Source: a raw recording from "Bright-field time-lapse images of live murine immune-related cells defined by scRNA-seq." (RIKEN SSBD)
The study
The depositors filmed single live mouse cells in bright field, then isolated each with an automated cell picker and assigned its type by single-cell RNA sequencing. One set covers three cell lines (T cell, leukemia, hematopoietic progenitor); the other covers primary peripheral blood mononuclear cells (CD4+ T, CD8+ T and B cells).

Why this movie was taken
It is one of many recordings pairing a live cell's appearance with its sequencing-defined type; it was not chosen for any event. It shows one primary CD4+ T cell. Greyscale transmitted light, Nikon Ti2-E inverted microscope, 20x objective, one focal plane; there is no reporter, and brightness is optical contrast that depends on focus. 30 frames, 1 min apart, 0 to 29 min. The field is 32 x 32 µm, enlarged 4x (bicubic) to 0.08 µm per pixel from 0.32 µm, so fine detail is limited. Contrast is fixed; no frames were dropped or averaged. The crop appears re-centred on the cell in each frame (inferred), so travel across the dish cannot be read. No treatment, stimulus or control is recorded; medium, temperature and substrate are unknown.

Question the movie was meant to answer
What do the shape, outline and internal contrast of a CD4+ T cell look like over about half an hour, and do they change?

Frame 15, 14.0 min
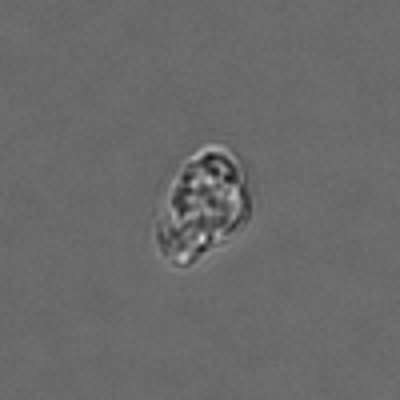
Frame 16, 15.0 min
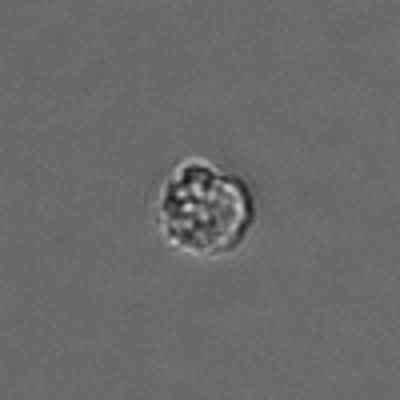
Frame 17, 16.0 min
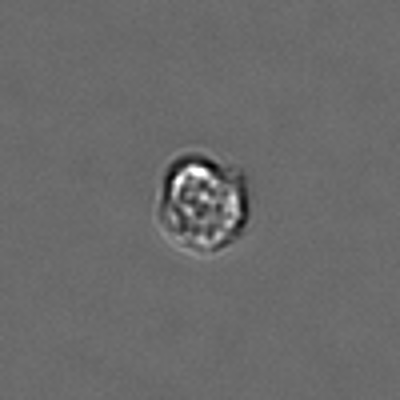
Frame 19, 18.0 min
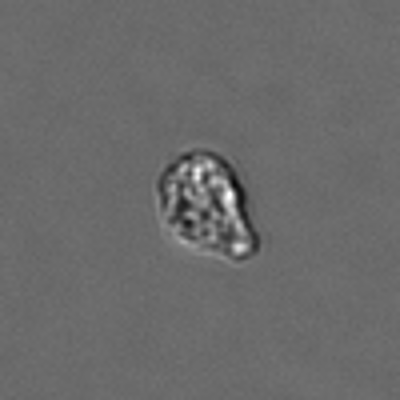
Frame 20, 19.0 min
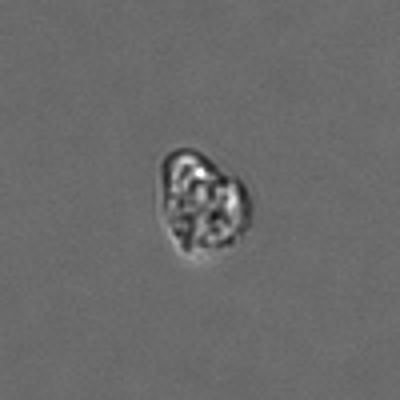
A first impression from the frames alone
Compact shapes may be a still-polarised cell tipped on end rather than a retracted one. Frames: after the elongated spells at 14, 22-24 and 26-27 min, compact shapes at 16, 25 and 28 min each show an unusually thick, strongly refracting cap on the side where the dome or cap had been. At 28 min most of the remaining rim is weak, as if that part lay at another height. Inference: the dome may not have been drawn in each time. The cell may have swung so that the dome pointed partly along the optical axis and acted as a small lens. If so, the cell may have stayed polarised from about 14 min, and the notes' repeated one-minute retractions and their conclusion of no lasting polarity would be partly a projection effect. Known: T cells often pivot on a small adhesive foot. Against it: the cap at 16 min follows a compact frame, and 21 min is compact with the dome still visible in profile, so real contraction must contribute.

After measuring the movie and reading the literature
Compact T cell: drawn in or tilted unresolved
A blood T cell that repeatedly lengthens and rounds up shows a curved strong edge in three compact moments; one of the three outlines is too wide for the long cell seen end-on, while a tilt in the other two can be neither shown nor excluded from a single focal plane.

The tests that would decide this, cell height and a front-rear marker, cannot be run on a one-plane movie, and the one test the first reader proposed came out negative: strong edges do not go with small area (rho near zero).

What is seen: from about 14 min this single CD4+ T cell alternates between elongated shapes, often with a dome at the upper end, and compact ones. Two of the three claimed caps, at 28 and 16 min, are the steepest edges of the 30 frames; the 25-min cap has a deep arc but is not steep overall. At 28 min the rest of the rim is weak and the contrast has mixed signs. By eye, the dome has a bright rim in most frames from 20 to 27 min and the caps a dark one, as if that part had crossed the focal plane. An automatic count is weaker: dark rim in 5 of 7 compact and 2 of 9 elongated frames (p = 0.13), and in 7 of 14 early round frames.

Is the cell on end? The five elongated frames predict end-on footprints of 38.5-47.9 um2. The 16-min frame (51.7) is too wide at every outline margin tried; 25 min (47.8) is at the limit and 28 min (45.0) fits. Volume does not separate the ideas at 25 and 28 min, because a tipped cell read as a ball gives 180-249 um3 and these frames give 229 and 206. Constant volume would make the capped cell shorter than its elongated length, but that sum assumes roundness. So nearly end-on is excluded for 1 of 3 caps, and partial tilt for none.

Projection, focus and lighting could have produced the appearance. Defocus drifts over the movie and, from 14 min, does not follow shape (p = 0.26). A fixed shading darkens upper-right edges, the way the 28-min cap faces.

Another CD4+ cell, plate5_20, the only other of five movies to lengthen and round, steepens its edges as its area falls (rho = -0.61, p = 0.0003), but mostly as an even ring. That suits rounding into a taller ball, though tipping also raises height.

I favour real contraction with some unequal height, about 65%. Tail-attached waving is known in Dictyostelium (PMC3212573) and one-end detachment in T cells (PMC8058417). Cause and persistence of polarity are untested. The useful remainder is a caution, for one cell: one-plane length traces may overstate retraction in one or two frames.

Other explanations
(a) Still-polarised cell swung nearly on end (about 8% as cause of most caps); partial tilt in at least one cap (about 40%). For: hand-read rim reversal, mixed signs at 28 min, 28-min footprint fits. Against: 16 min too wide; area-cap correlation nil; rim reversal not significant (p = 0.13) and present in elongated 18-19 min and in half of the round early frames.
(b) Focus change of stage or whole cell. Contributes, about 85%. For: defocus moment drifts from +27 to about -12 at 16, 25, 28 min, but also -14 and -16 in elongated 18 and 27 min. It does not follow shape in 14-29 min (rho with aspect ratio 0.30, p = 0.26); whole-movie correlations (rho -0.56; +0.64) are confounded by drift. Against as sole cause: mixed signs within a frame, which unequal thickness and shading may also give.
(c) Fixed slanted-light shading. Contributes to cap direction, especially 28 min. Against as sole cause: the 25-min arc faces upper left and dome tips have bright upper rims.
(d) A new bleb or nuclear bulge as the lens: not separable at 1-min spacing.

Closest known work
Nearest: PMC3212573 (opened at matching passages): Dictyostelium cells sometimes attached only by the tail while the rest moves freely ('waving'; 5-10% of wild-type cells). Same: one end anchored, rest off the surface. Differs: organism; not used to reinterpret compact frames.
PMC8058417 (opened at matching passages): human effector T cells with front attached and rear detached or the reverse; uropods often detached on ICAM-1; swimming above Pluronic. Same: a polarised T cell with an end off the surface. Differs: activated human cells on defined ligands, no end-on projection.
PMC11520405 (opened at matching passages): motile immune cells leave the focal plane and cause segmentation errors. Same: focus confound. Differs: phase contrast in nanowells.
PMC2276041 (abstract only): T cells in collagen, rapid directional oscillation; no test of this claim.
Left as new: only the untested suggestion that some apparent retractions of a mouse blood CD4+ T cell are partly projection.

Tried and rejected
Defocus second moment as height: dominated by drift and background. Mask-aligned rim map: mask slack mixes halo and rim. First cap index missed the 28-min cap. Inverse-Laplacian map: local sign only; assumes thin weak phase, and slanted light leaks in. Tip azimuths in a check chosen by eye; the automatic repeat weakened the contrast. Volume argument weakened after the end-on prediction was run; my earlier footprint range of 38-46 um2 was too narrow and is corrected to 38.5-47.9. Up/down sign not calibrated. Searches 21-23 found nothing relevant.

